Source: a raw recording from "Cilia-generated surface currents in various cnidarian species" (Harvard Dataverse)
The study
Live cnidarians of many groups (corals, anemones, corallimorpharians, zoanthids, octocorals, hydrozoans and jellyfish groups) were filmed after a concentrated suspension of fluorescent beads was applied, to trace any water movement along the body surface. There are usually three specimens or colonies per species, and no treatments or controls are recorded.

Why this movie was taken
It is one recording of that survey, specimen #1 of Corynactis viridis, a corallimorpharian: a skeleton-free polyp with knob-tipped tentacles around an oral disc. Beads are 63-75 µm and appear as bright dots, clumps or clouds, or as discs when out of focus; glow makes them look larger than they are. Single-view magnified colour video under red fluorescence lighting; no tissue stain is recorded and cilia are not labelled. The animal's orientation, the time of bead application and the scale are not recorded. The excerpt, chosen for a steady view, covers 12.0 to 51.9 s of a 134 s video: 300 frames, 0.1335 s apart (one in 4 kept), shrunk and cropped. Beads can also move by sinking, leftover flow or the animal's own movements, and can stick in mucus; whole-view shifts and focus or brightness changes can come from the camera or operator.

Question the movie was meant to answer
Do beads move along the surface of this polyp, and if so where, in which direction and how fast?

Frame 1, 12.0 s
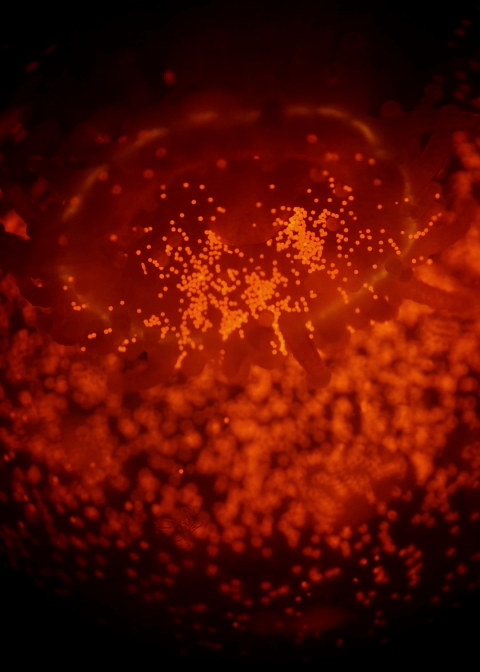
This polyp of Corynactis viridis is expanded, its oral disc turned obliquely toward us and ringed by short tentacles with rounded tips. The smooth, dome-like swelling near the middle of the disc is probably the raised mouth region (hypostome). The surface is an epithelium over a thin mesoglea and a gastric cavity, with no skeleton. In many anthozoans, epidermal cilia and mucus carry particles across the disc, either outward to clean it or toward the mouth to feed, while muscles bend the tentacles and reshape the disc. Whether cilia drive such transport here is what the beads are meant to test, since neither cilia nor mucus is labelled.

The disc is already loaded: sharp beads lie singly and in several dense clumps around one side of the central swelling, which itself is nearly bare. Short files of beads reach the disc margin between tentacle bases, perhaps held in grooves or mucus strands. This patchiness could reflect earlier transport, but also uneven settling or sticking, and one frame cannot separate these or show direction or speed. The blurred beads beyond the tentacles lie out of the disc's focal plane, probably on the surroundings, and can serve as a reference for drift or camera movement.

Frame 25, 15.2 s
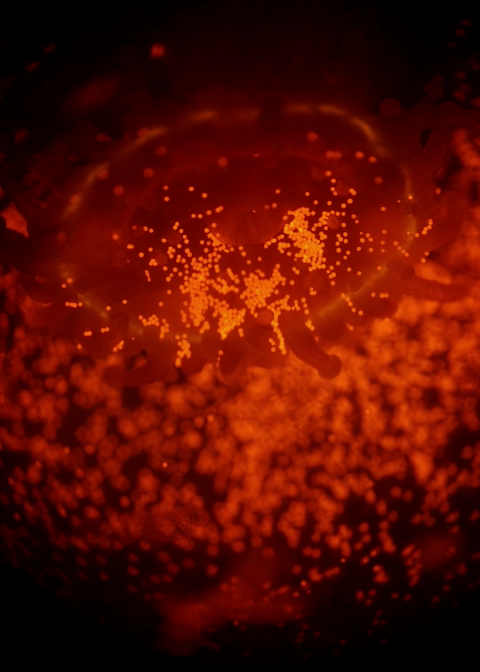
The polyp is moving loose beads in two directions at once: outward over parts of its outer disc and inward close to the mouth swelling. On the flank that carries the dense side clump, scattered beads between the clump and the margin creep outward, mostly by one to two bead widths in 3.2 s, and several beads near the margin on the other side do the same. On the opposite flank of the swelling, beads instead slide one to three bead widths toward its base. Two beads climb the swelling's near face by three to four bead widths, and one of them is left half hidden at the crest. The dense clumps barely move. Opposite directions over settled background beads that stay still make camera motion or a single water current an unlikely cause. Epidermal cilia driving mucus differently in the two zones could explain them, although local muscular stretching remains possible.

Muscles are active too: one tentacle beside the bead files swings its knobbed tip sideways, and a marginal file of beads bunches up, probably carried by its tentacle. Faint radial creases now show on the central swelling, consistent with the folded mouth region suggested earlier. Beyond the disc, two free beads and a hazy cloud drift in a common direction, so the surrounding water is moving and their motion says little about transport by the polyp.

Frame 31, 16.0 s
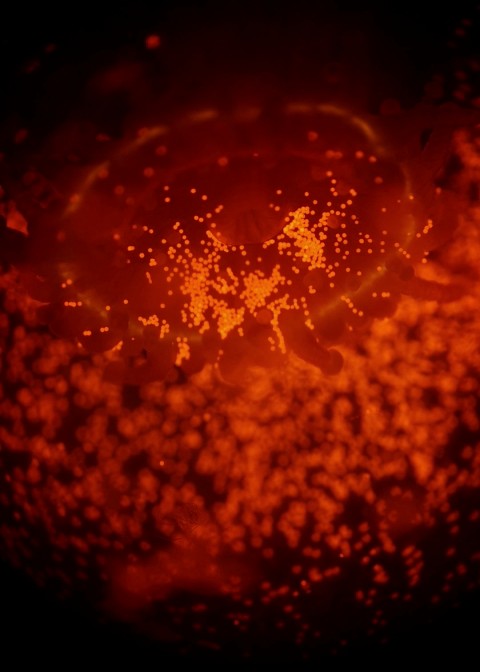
The polyp keeps its expanded posture, and its oral-disc surface carries the beads very little over this 0.8 s. The dense clumps beside the creased central swelling keep their shape, and most loose beads and marginal files shift by less than about a bead width, too little to test the two-way creep seen over the previous 3 s. At the crest of the swelling, the half-hidden bead that had climbed there slips out of sight. It has gone behind the crest or into a mouth opening there, which this view cannot separate. The clumps' persistence suggests beads sticking to mucus or to each other, although friction on the disc could also hold them.

The tentacle beside the bead files has nearly stopped its sideways swing, its knobbed tip moving only slightly, so muscle activity there is modest.

The surrounding water moves much faster: the hazy cloud and free beads off the disc keep drifting the same way past stationary settled beads. The cloud travels farthest, probably because it lies in another water layer. Beads on the disc do not follow this flow, so it hardly reaches them or they are held in place.

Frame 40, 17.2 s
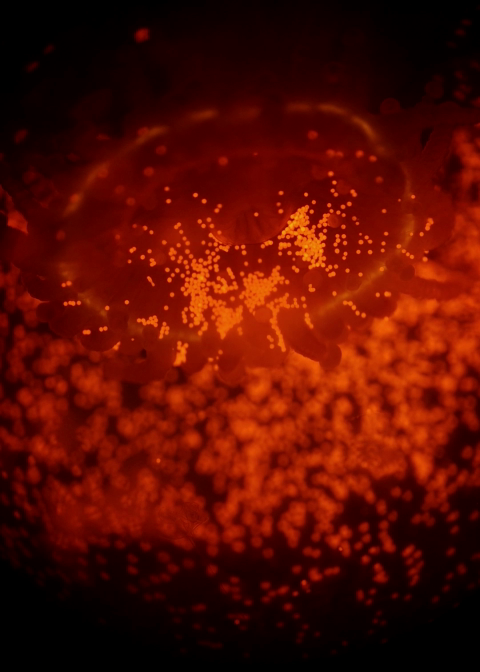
The polyp stays expanded while its muscles make small adjustments, and traffic over the mouth swelling turns out to run both ways. At about 16.9 s a bead comes into view from behind the crest of the swelling, first half hidden, then whole, and starts down its near face. It may have come over from the far slope or out of the mouth. The long tentacle beside the bead files draws its knobbed tip slightly back toward the disc, and a neighbouring tentacle on the same margin shifts, probably carrying the two beads beside it. This could be longitudinal muscle shortening a tentacle, though tilting out of the focal plane would look similar.

On the disc, the clumps keep their shape and loose beads move by at most about a bead width. Beads on the outer flank beyond the side clump still tend outward, so the creep there continues slowly.

Meanwhile, the hazy cloud sweeps many bead widths toward the polyp's near side over stationary settled beads. A free bead beyond the far margin moves the same general way, away from the polyp, so this looks like water passing by rather than inflow converging on the mouth.

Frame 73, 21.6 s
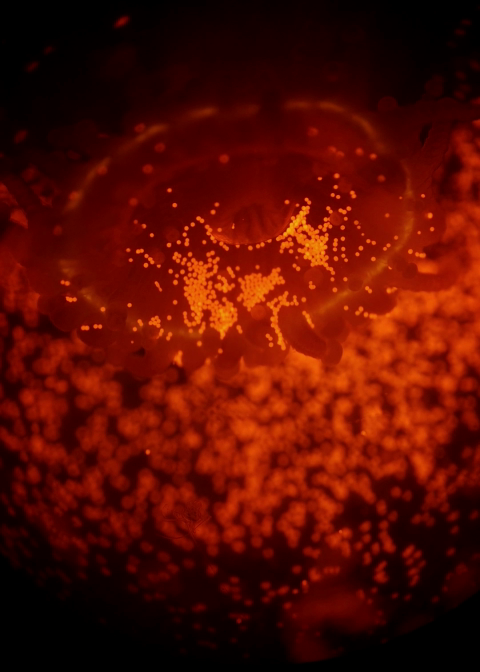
The polyp is gathering beads around the base of its central swelling. Beads slide in along both flanks, two isolated ones by more than four bead widths in 4.4 s, and a nearly continuous string now lines the swelling's near edge, where they were more scattered before. The adjoining clump also packs more tightly against the swelling, whose creases are clearer. Cilia are probably carrying beads locally inward, though muscles or fluid pressure deepening the groove at the base could help. Farther out, beads on the flank beyond the side clump still creep toward the margin at about half a bead width per second, so the disc has inward and outward zones.

The swelling's face carries beads both ways. The bead that appeared at its crest slides about four bead widths down, stops, then climbs again and slips behind the crest at about 20.0 s. Soon after, a joined pair leaves the basal string and climbs two to three bead widths. Opposing ciliary tracts in the folds, or a small eddy over the mouth, could do this.

At the near margin, one bead file shortens and dims, probably as its tentacle carries it down or out of focus. Haze crosses the disc from near side to far side within about 4 s, yet the clumps stay put, so beads there are shielded from the passing water or held, perhaps by mucus.

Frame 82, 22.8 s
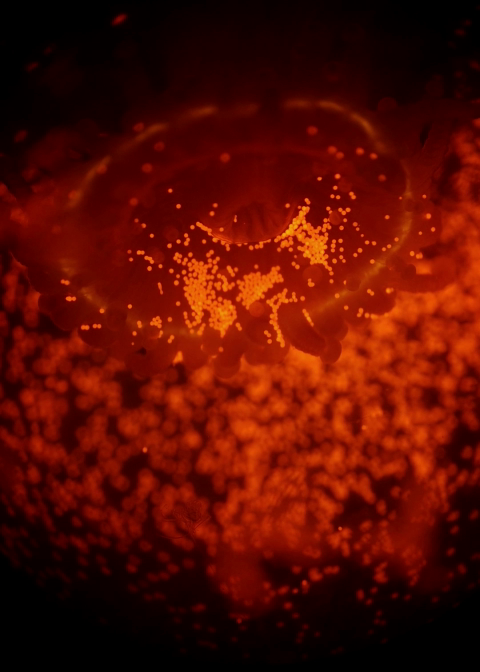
The polyp holds its expanded posture over this 1.2 s, and most of its oral disc carries the beads almost nowhere. The exception is the creased mouth swelling, where the joined pair of beads creeps about one bead width farther up the near face. The string around the swelling's base persists and looks slightly more continuous on one flank, but its beads move by no more than about a bead width, and the clumps keep their outlines. Gathering at the base has therefore slowed while lifting on the face continues, which suits cilia acting locally better than reshaping of the whole mouth region. A few marginal tentacles shift only slightly, so muscle activity is low.

Beyond the near margin, two new hazy clouds sweep toward the polyp, spreading as they cross stationary settled beads by roughly ten or more bead widths. They probably ride residual flow in the water, perhaps from the bead application, and are still too far away to show any pumping by the polyp.

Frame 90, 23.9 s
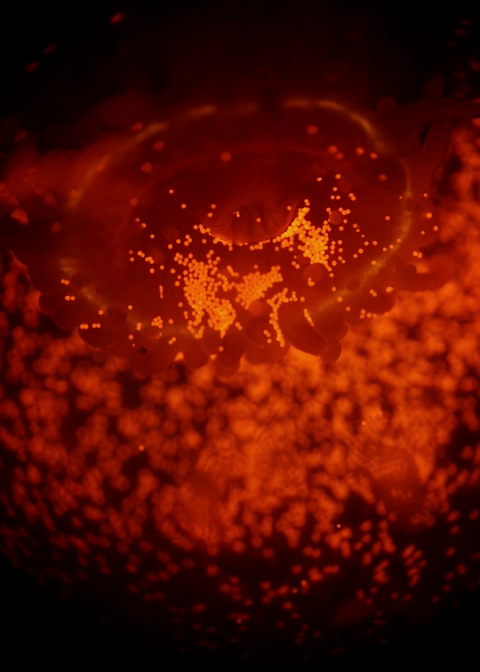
The polyp's mouth swelling is carrying beads in opposite directions, while the disc around it is nearly still. At about 23.3 s a bead comes out from behind the crest and slides nearly three bead widths down the near face in half a second. At the same time a bead on the flank opposite the side clump climbs along a fold and reaches the joined pair already partway up. Both directions at once argue against a tilt of the whole swelling. Cilia beating differently on neighbouring folds, or a small eddy near the mouth, could explain it. In black corals, cilia-driven flow carries particles to the mouth, makes small eddies over it when open, and sometimes accompanies ejection from it (PMC13319206); whether this bead left the mouth or came over the far slope is hidden here.

The clumps and the string at the swelling's base persist, and most other beads shift by no more than about a bead width.

The clouds beyond the near margin continue toward the polyp, spreading and fading into the haze. Isolated sharp beads there creep only about a bead width in roughly the same direction, so the water probably moves at different speeds in different layers. The tentacles show no clear feeding response such as bending inward.

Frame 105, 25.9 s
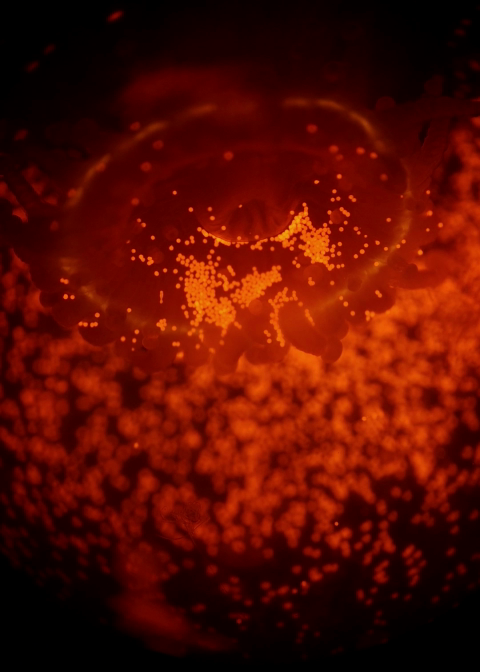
The polyp keeps moving beads both up and down its mouth swelling. The bead that came over the crest slides on to the swelling's base, and a second bead, which had climbed the flank to join the pair, breaks away and slides about four bead widths down beside it. Meanwhile the last of the pair dwindles to a half-hidden spot at the crest, and a third bead climbs the flank by about five bead widths in under a second and reaches the crest edge. Cilia on different folds could drive these opposing paths, as could a small eddy above the mouth. Nothing shows whether beads at the crest enter the mouth.

Around the swelling, sparse beads on opposite flanks each shift inward by about half a bead width, and the string at the base fills in slightly, while rim and blurred far-disc beads hardly move, so camera drift or a single current is unlikely. The dense clumps stay put, probably stuck or tangled.

A haze cloud sweeps over or behind the far margin, covering tens of bead widths, while another enters from beyond the near side. Both keep the earlier direction of passing water, and the disc beads do not follow.

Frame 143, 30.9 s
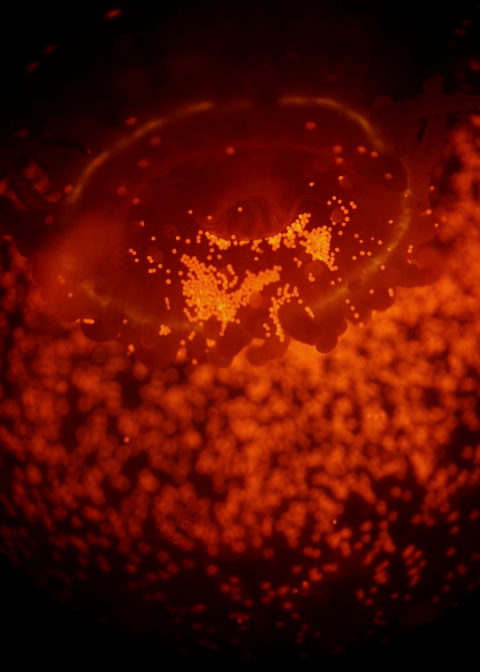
The polyp moves beads toward its mouth more clearly now. One isolated bead beside the mouth swelling, on the flank opposite the side clump, glides steadily inward along the disc, about five bead widths in 5 s, while blurred beads on the far disc shift slightly outward, so simple contraction of the whole disc does not explain its path. On the swelling, a bead first slides down the near face to the base by about 28 s. At about 29 s a bead leaves the base and climbs some four bead widths in under a second, then slows to a creep below the crest, and another climbs a flank fold and slips behind the crest edge. Cilia carrying a mucus film probably could do this, though local muscle pull or near-surface water flow remain possible.

The bead mass near the tentacles closes its gaps into one packed patch, while the string at the swelling's base breaks into small packets. Mucus binding beads together, with folds shifting beneath, may explain both. A bead file at the near margin is drawn inward by about a bead width, so near-side muscle is beginning to contribute.

Off the disc, a haze cloud sweeps roughly ten bead widths per second to the polyp's flank, far faster than the beads on the disc.

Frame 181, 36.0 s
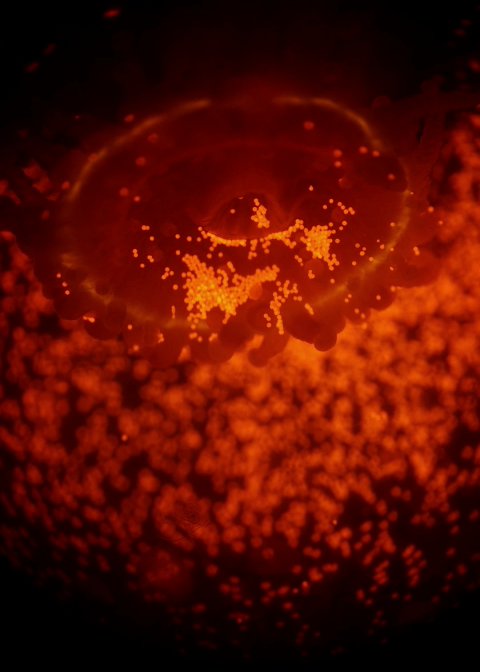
The polyp is now carrying beads in numbers onto its mouth region, the strongest sign yet of inward transport. From about 31.9 s a group of about ten breaks away from the string and clump at one end of the creased swelling's base and moves up its face, at some four to six bead widths per second at first, then much more slowly. A second batch follows between about 34.5 and 36 s, so some fifteen or more beads now lie packed on the face. Single beads on the opposite part of the face also rise, and two of them shrink to half-moons at the crest, one of them already gone from view. They may have entered the mouth or slipped behind the crest; swallowing is not visible. Ciliated epidermis hauling mucus-bound beads probably explains these converging paths better than passing water, though folding of the mouth region may help.

The near margin's bead file and a small tentacle on the disc draw inward by about one and a half to two bead widths, so near-side muscle is contracting slowly. That is far slower than the climb, and the side clump hardly shifts.

The string at the base is continuous again along one stretch, probably resupplied from the disc. The haze passes along the polyp's flank and over the far rim without turning toward the mouth.

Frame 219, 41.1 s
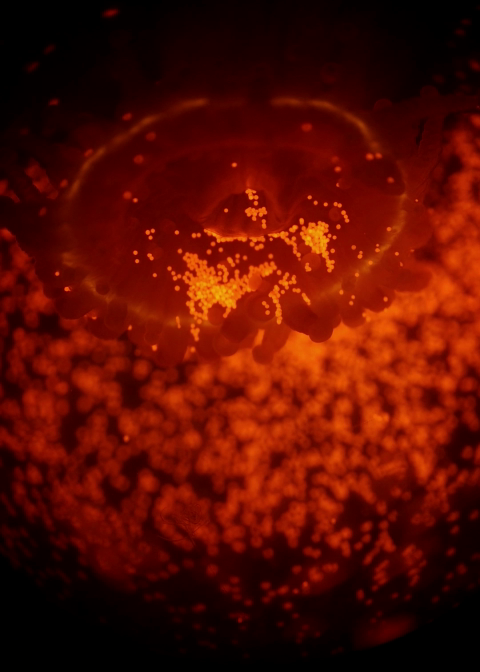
The polyp keeps feeding beads onto its mouth region, but the transport is uneven. Early in the interval more beads climb from the clump beside the swelling, making a nearly continuous file of about twenty up its face. Progress then slows: the leading beads edge only a bead width or two, reaching the far crest, and the packed group loosens into a straggling line. The band linking clump and swelling thins, so supply has probably dropped. Beads do pass the crest: one from the opposite part of the face and one beside the file shrink to half-moons there and disappear between about 37.5 and 39.5 s. They do not reappear on the visible far disc, which fits entry into a mouth near the crest, although the far slope could hide them.

Muscles contribute too. The side clump and the disc around it shift inward together by about a bead width early on, and the near bead file and near-margin tentacles draw in by about two, while settled background beads stay still. This continues the slow contraction of the near side. A sharp bead appears beyond the crest and drifts more than three bead widths toward it; it may be sinking through the water, so I would not count it as surface transport.

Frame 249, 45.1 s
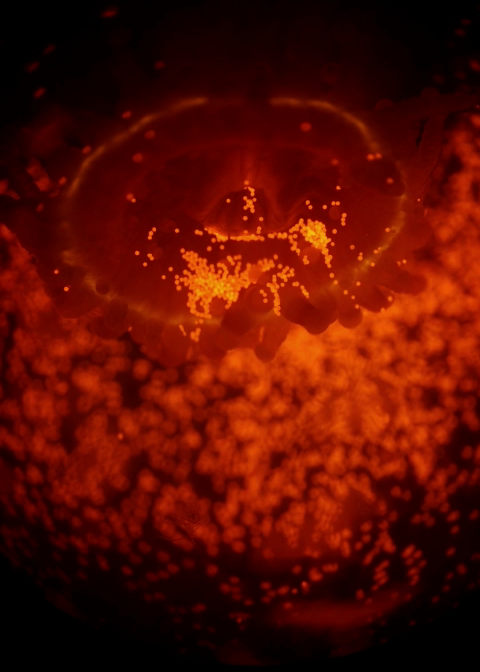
The polyp continues drawing beads toward the top of its mouth swelling, now apparently from several sides. The bead beyond the crest, which I suspected was sinking, advances steadily, then bends sideways to join the head of the file. Another climbs about two bead widths up the opposite part of the near face, and from about 42.3 s a small group of about four lifts off the basal string by two to three bead widths. One or two beads from the file slip back a little meanwhile, so the transport is not strictly one-way. Convergence on one spot makes ciliated epidermis pulling mucus toward the mouth more plausible, although sinking or fold movement could still explain individual paths.

The file's link to the side clump is largely lost, and despite the new arrivals the face now holds fewer beads. Those at the head of the file appear as slivers at the crest and go, probably into the mouth or behind the crest, but no swallowing is visible.

Muscles keep drawing in the near disc: the near bead file moves about two bead widths inward, the clumps by half to one, leaving some marginal beads separated. Successive haze clouds sweep toward the polyp over stationary settled beads at about ten bead widths per second or more, much faster than the surface transport, so passing water alone does not explain it.

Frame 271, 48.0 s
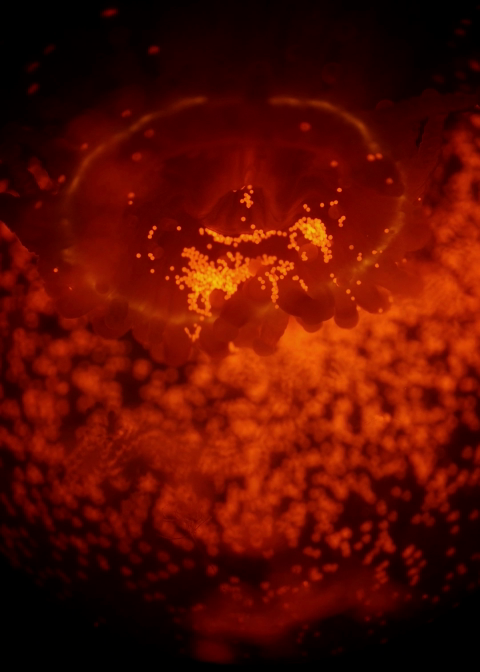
The polyp lifts another packet and gathers beads at the crest of its mouth swelling. At about 45.5 s some five beads leave the basal string and climb roughly four bead widths in a second. Two or so join the straggling file, which tightens into a cluster of about seven, but three slide back down to the string after 47 s. At the crest, the bead from the opposite part of the face and others from the head of the file shrink to slivers as they pass behind the edge. Fewer beads remain on the face than before, so some were probably taken in or hidden. Cilia drawing mucus toward a mouth opening there would explain the convergence, and the slide back suggests that beads not caught in the strand are easily lost.

At the swelling's base, the string that had looked like a thin streak on one flank broadens into separate beads, probably as the groove tilts open as well as by resupply from the disc.

Muscles are contracting the near side: several marginal tentacles draw in, and the side clump and the near arm of the large clump move about a bead width toward the mouth, the near bead file about two, while settled background beads stay still. Part of the inward movement on the disc is therefore muscular. Passing haze still crosses without carrying beads along.

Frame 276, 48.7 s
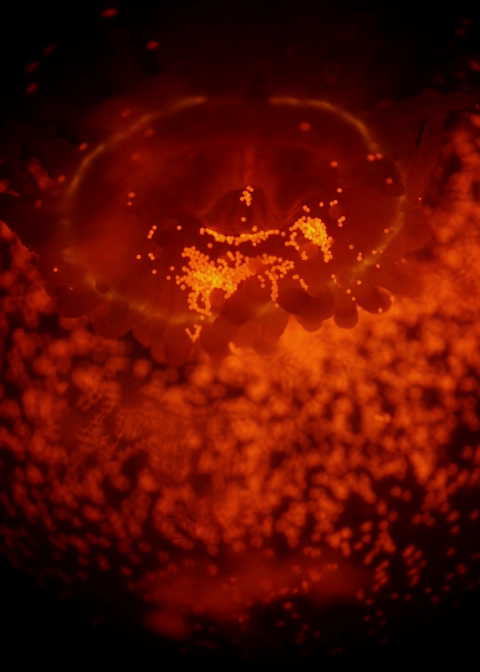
The polyp keeps its gathered beads near the crest of the mouth swelling over this 0.7 s. Two half-hidden beads at the crest edge finish slipping out of sight, into the mouth or behind the crest, while the cluster, the lower bead beneath it, the string at the base and both clumps shift by less than about a bead width. A bead left near the base of the face sinks back to the string, so no new lift has begun. At the slow rates of the cluster, ciliary transport would hardly show over so short a time, so its stillness neither supports nor weakens it. The near disc still draws inward at about 0.3 bead width per second over settled background beads that stay still, so the contraction continues, though it is hard to see at this interval.

The surrounding water keeps moving: a haze bank beyond the near side advances roughly five or more bead widths toward the polyp over stationary settled beads, while a free bead beyond the far rim moves about one bead width away. This same-way passage across the animal still looks like residual flow, and the still beads on the disc show how little it disturbs them, perhaps because mucus or slow water near the surface holds them.

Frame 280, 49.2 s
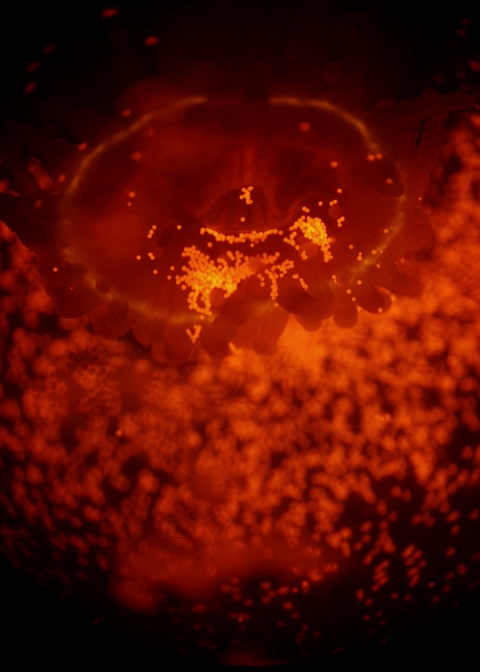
The polyp sends one more bead up its mouth swelling. Within about 0.5 s a single bead leaves the base of the near face, passes the lone lower bead, which stays where it is, and joins the cluster at the crest some five to six bead widths above. This is about ten bead widths per second, the quickest climb so far, while the neighbouring string and both large clumps stay put. Cilia, or a thin stream of water they drive, could move a free bead that fast, whereas tissue contraction would have carried its neighbours too. The cluster itself shifts by less than a bead width, probably bound by mucus, and no bead visibly enters the mouth. The near disc still draws in very slowly.

Beyond the near margin, the haze bank advances obliquely toward the polyp by several bead widths and uncovers stationary settled beads behind it, while another cloud enters farther out. Its sideways component shows that the flow is not aimed at the mouth, so residual water movement still explains it better than pumping by the polyp.

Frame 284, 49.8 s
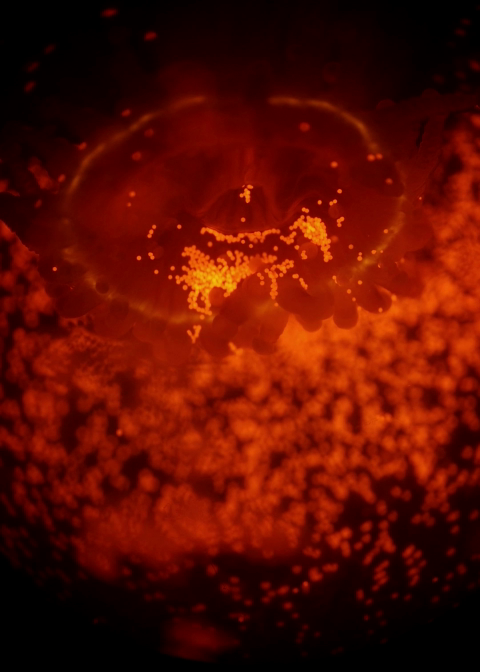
The polyp again leaves most of its gathered beads almost where they were over this 0.6 s. The cluster at the crest of the mouth swelling narrows because a bead on its upper edge shrinks to a sliver as it slips behind the crest. The single bead below it, the string at the base and both large clumps hold their places. Beads are therefore leaving the top of the cluster singly while mucus probably holds the rest. Whether they enter a mouth opening or only pass onto the hidden far slope cannot be seen. The near disc's slow drawing-in has almost stopped.

The water is far from still: the haze bank keeps advancing, and the cloud behind it travels roughly ten bead widths obliquely toward the polyp, past settled beads that stay put. Thin haze now veils some near-side tentacles, suggesting that it passes over them, while haze above the far disc clears without carrying beads away. The tentacles show no clear bending or capture response.

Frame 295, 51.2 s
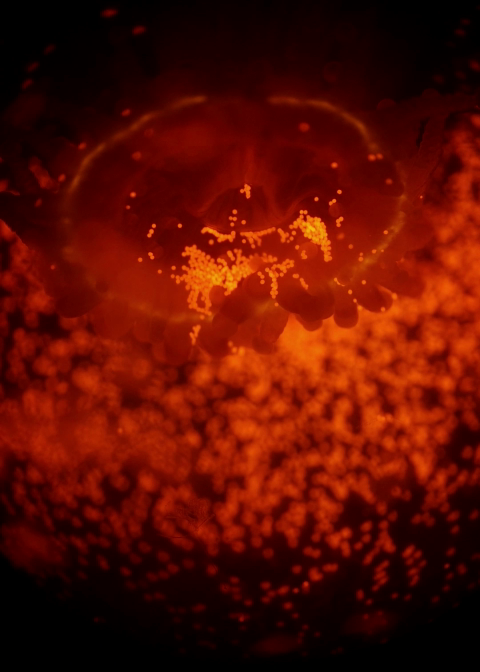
The polyp lifts another packet onto its mouth region. At about 50.6 s some three or four beads leave the string at the base of the swelling and climb its near face by up to about four bead widths within 0.7 s, passing beside the lone bead already there and leaving a gap in the string. The crest cluster and both large clumps hardly move, so contraction of the whole disc is unlikely. Cilia pulling a small mucus-bound packet would explain this local, group-wise release, like the larger one before 36.0 s, though a shifting fold could also help. At the crest, the uppermost beads shrink to slivers and one or two are lost from view, while the rest of the cluster stays outside. That fits slow, bead-by-bead entry into a mouth at the crest, although the far slope may simply hide them.

The outer haze cloud travels about thirty bead widths, mostly sideways past the polyp, which further supports passing flow over inflow drawn by the mouth. The near tentacles, clearer as haze leaves them, show no capture response.

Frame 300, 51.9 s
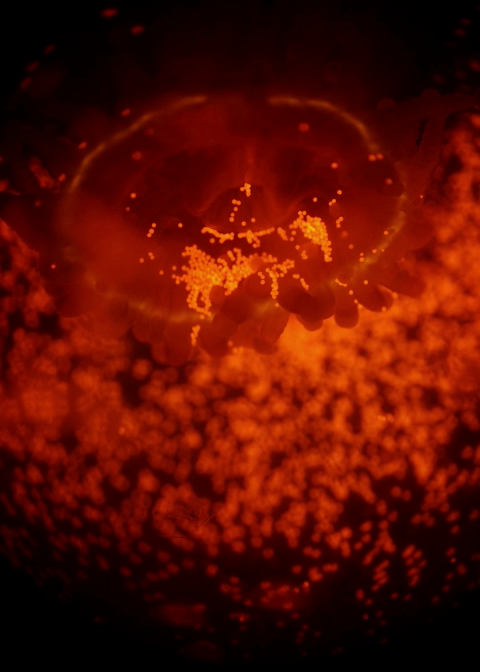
The polyp keeps moving the newly released packet up its mouth swelling. Over 0.7 s the leading beads climb about one to two bead widths toward the crest cluster, spreading into a loose file, and another bead seems to detach from the string at the base. The crest cluster, the rest of the string and both large clumps barely move, so this is local haulage rather than contraction of the disc. Cilia drawing out a mucus strand probably explain it, although a sliding fold is not excluded. The packet starts nearer the flank opposite the side clump than the earlier large groups did, yet heads for the same part of the crest, which suggests that several stretches of the basal groove feed one spot. Whether the polyp swallows the beads remains unknown, since what happens behind the crest is hidden and the present cluster stays outside.

Beyond the near side, two haze clouds travel roughly fifteen bead widths, mainly sideways with a smaller component toward the polyp, over settled beads that stay put. That flow is much faster and differently directed, so it is unlikely to be what lifts the beads.

